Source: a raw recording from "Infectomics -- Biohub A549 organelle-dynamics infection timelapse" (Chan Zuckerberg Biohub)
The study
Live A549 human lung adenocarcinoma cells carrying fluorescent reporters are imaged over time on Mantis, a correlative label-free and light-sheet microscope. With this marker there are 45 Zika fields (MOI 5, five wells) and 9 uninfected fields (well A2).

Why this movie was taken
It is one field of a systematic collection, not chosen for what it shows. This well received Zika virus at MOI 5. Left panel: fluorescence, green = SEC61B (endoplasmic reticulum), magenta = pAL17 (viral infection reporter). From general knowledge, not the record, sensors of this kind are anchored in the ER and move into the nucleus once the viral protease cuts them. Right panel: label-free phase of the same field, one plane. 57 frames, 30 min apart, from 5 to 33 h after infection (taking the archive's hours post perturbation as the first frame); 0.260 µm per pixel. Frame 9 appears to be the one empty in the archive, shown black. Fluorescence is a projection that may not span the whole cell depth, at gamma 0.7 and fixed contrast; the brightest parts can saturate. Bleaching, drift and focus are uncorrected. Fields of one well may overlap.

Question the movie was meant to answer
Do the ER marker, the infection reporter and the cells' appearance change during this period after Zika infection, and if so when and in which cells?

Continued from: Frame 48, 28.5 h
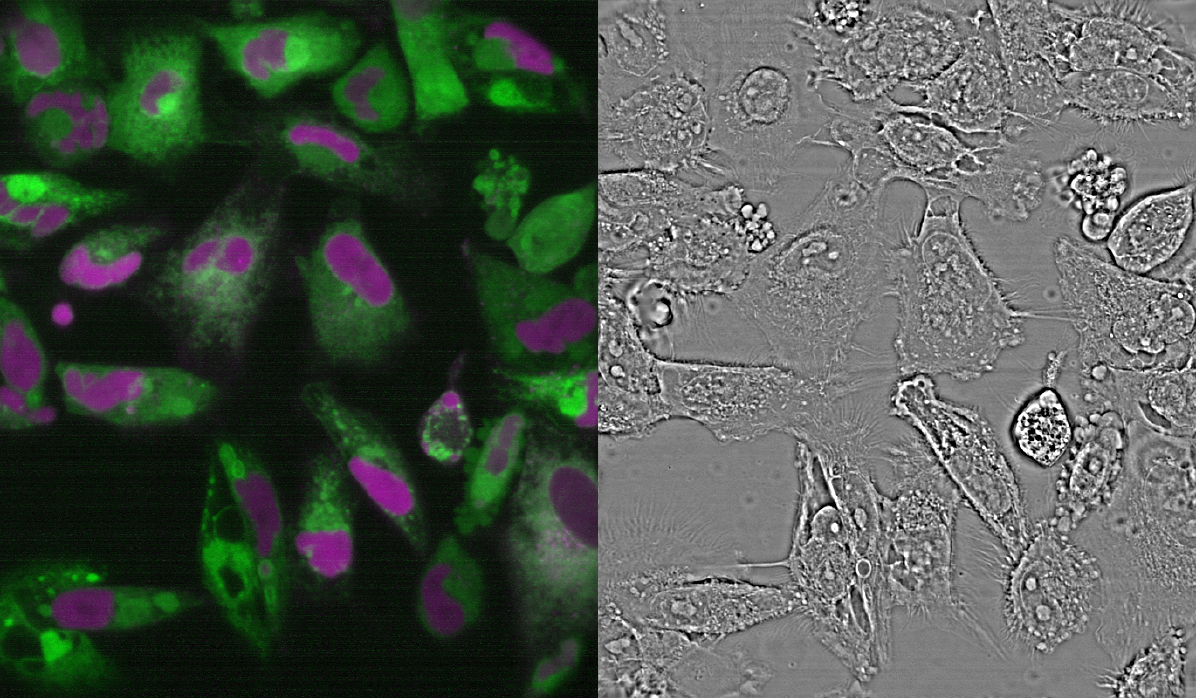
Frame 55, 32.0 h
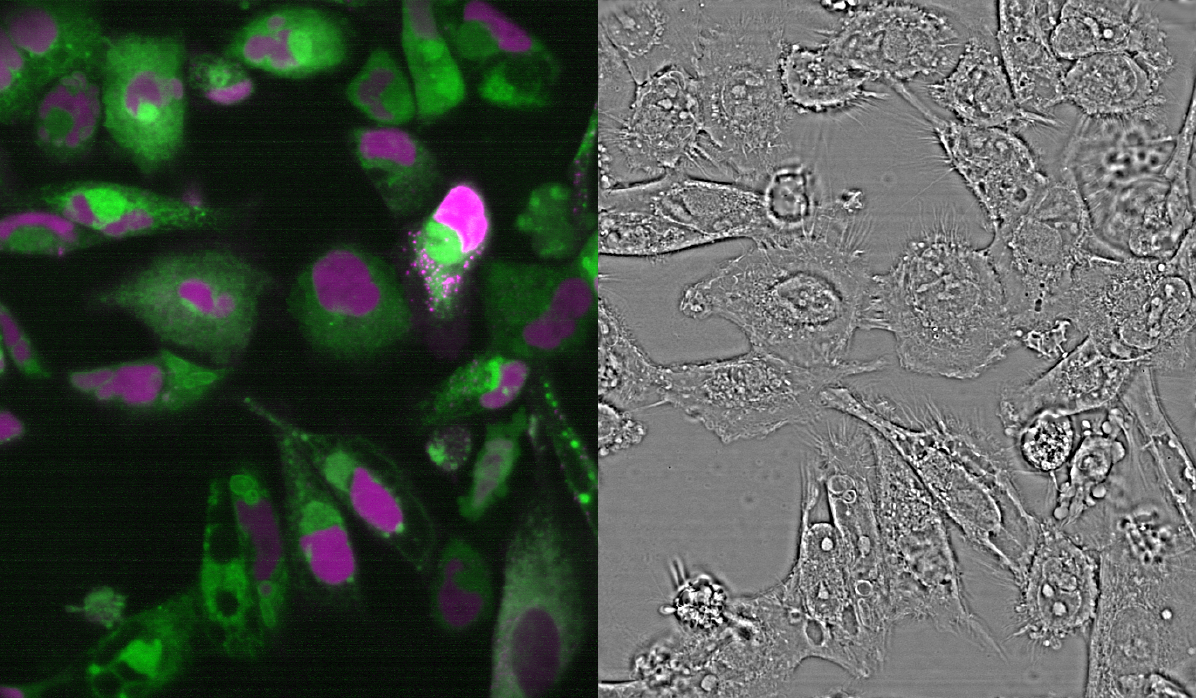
Reporter-positive cells are now on divergent courses. A cell with by far the strongest nuclear reporter crawls in from the right edge after 29 h. It carries a large, compact ER body cupped in its indented nucleus, with reporter puncta ahead, a combination that fits advanced infection. Because it arrives already bright, high sensor expression is an alternative and its onset is unknown. It also shows that this state permits sustained migration.

The upper sister of the central-right cell makes its clearest gain: by 30.5 h its nucleus has reopened to about twice its 28.5 h area and is denser still, so compaction cannot explain the rise and cleavage continues.

The bottom-left reporter cell shrinks abruptly by 30 h, then becomes blebbed and refractile while its nuclear reporter disappears, so its earlier respreading was only a reprieve before probable death. The smooth, low-reporter cell at the right fragments into ER-containing blebs between 29 and 29.5 h. Its faint nuclear reporter had nearly doubled between 19.5 and 23.5 h and came to exceed its surroundings, so it was possibly infected despite looking negative.

Nuclear folding partly reverses in two suspected cleavage cells: the tapered cell elongates around a smoother, still strongly reporting nucleus, while the central-right cell's nucleus broadens and its reporter dims slightly, probably as it flattens. Folding is therefore not a one-way viral effect.

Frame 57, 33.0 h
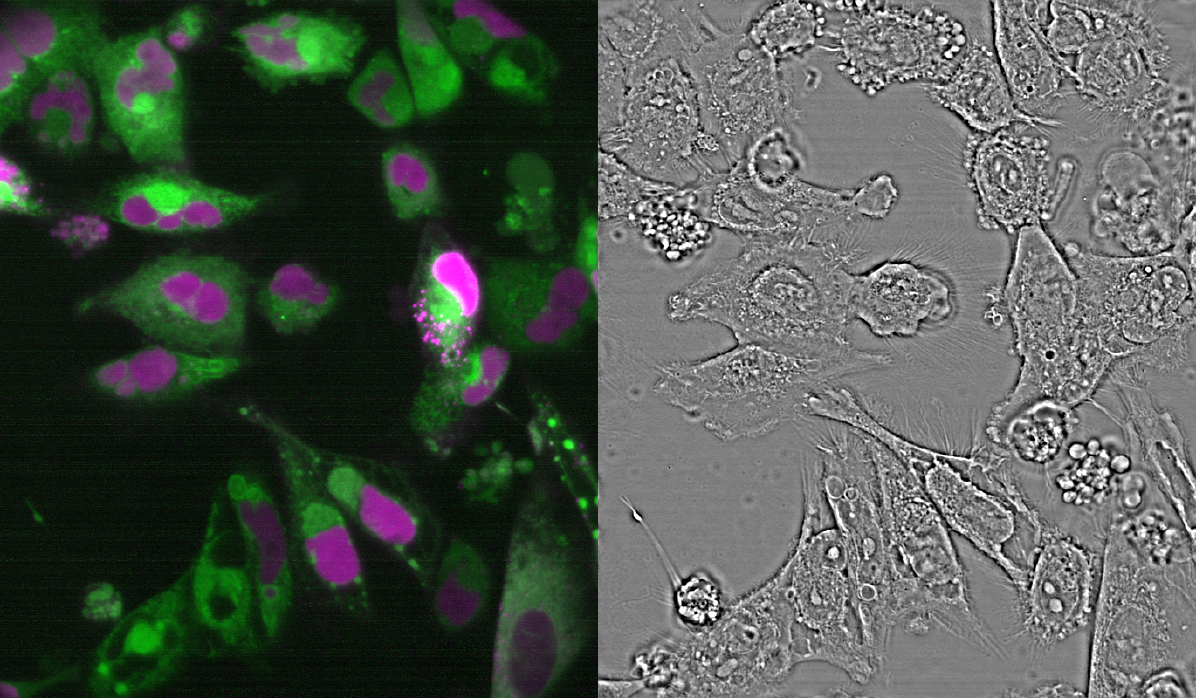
Cell contraction and death now outpace any new reporter gain. The central-right suspected-cleavage cell stays spread until 32.5 h, then shrinks to a fraction of its area with a small, lobed, still ER-lined nucleus. Its reporter does not brighten with this compaction, which weakens my explanation that flattening caused the earlier dimming; loss or leakage is possible, though a taller nucleus may exceed the projection. Virus-induced damage fits, but such contractions have reversed before.

At the left edge, an elongated reporter-positive cell is replaced by 32.5 h by refractile blebs carrying reporter, probably apoptosis. The low-reporter cell that had been blebbing at the lower right also breaks up. Its weak reporter had long been mostly nuclear, so it too may have been infected.

The brightest cell migrates on as its nucleus bends into a crescent and its ER body becomes less sharply bounded, showing that these bodies are dynamic.

By 33 h nearly every scorable nucleus holds at least twice the reporter around it, while in the uninfected well nuclear reporter stays below its surroundings, the ER stays diffuse and the cells have spread to cover more of the field. Sensor cleavage, compact ER and cell loss therefore go with Zika exposure, though folding and occasional death alone do not diagnose infection.

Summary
Zika builds its polyprotein at the ER, where viral protease should cut the pAL17 sensor and free a reporter for nuclear import. At 5 h, SEC61B mostly marked a fine reticulum, and reporter lay in many nuclei, over the ER and in puncta, as in the uninfected well. The cells kept crawling and dividing, with most divisions seen at 6–16 h. Reporter left nuclei at mitosis and returned within about a frame, probably by re-import.

A first wave of nuclear gain began near 10 h, after a hint in one cell from 8 h, and levelled off by about 14–15 h. Nuclei holding at least twice the reporter around them rose from one in six at 9.5 h to over half at 13.5 h and nearly all by 33 h. Two late sister pairs gained from about 20, 22.5 and 25 h. Compact ER bodies, often beside indented nuclei, became clear from about 16 h. Contraction and fragmentation increased after 21 h, and cell cover fell by about half.

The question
Largely answered for the reporter. Its nuclear rise from about 10 h also occurs in fields of two other Zika wells, whereas in overlapping fields of the one uninfected well nuclear reporter only fades and stays at or below its surroundings. Fading cytoplasm and puncta are not evidence by themselves, since they fade without virus too. The late risers are both daughters of the spindle cell that divided at 15 h (about 20 h) and the two daughters of the central cell that divided at 7 h (about 22.5 and 25 h). ER changes from reticulum to compact bodies, absent from the uninfected fields by eye, after the first reporter wave. Uninfected cells spread and multiply while these shrink and fragment, so cell loss also goes with exposure. Cells with little or no sensor cannot be dated, and which deaths are viral remains open.

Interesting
1. Compact ER bodies sit in nuclear notches. In A549 cells, Zika replication vesicles cluster on one side of the nucleus at the microtubule-organising centre (PMC13288479); in HeLa cells, Zika ER clusters converge there from about 16 h, reportedly without microtubules (PMC10754076). Overexpression alone is less likely, as uninfected cells carry the same marker. I am confident of the structure and fairly confident of its link to infection. Staining for dsRNA, NS3 and centrosomes, with correlative electron microscopy, would test it.

2. Cells divide after the sensor shifts. A right-edge cell whose nucleus brightened from 10.5 h divided at 14–15 h, and the kidney-nucleus cell did at 23.5–24.5 h, both passing strong reporter to two daughters. Conversely, two dim mothers gave dim daughters that turned on hours later, one pair almost together. Late infection from neighbours or slow replication could explain this. Lineage tracking with viral RNA staining and a protease-resistant sensor would separate them.

3. Dying cells that look reporter-poor may still be infected. Three low-sensor cells that fragmented had first moved what reporter they held into the nucleus, while a cell with almost none could not report. Bystander death or imaging stress remain possible, and some blebbing cells recovered. Caspase and viral-antigen staining, with unimaged controls, would help.

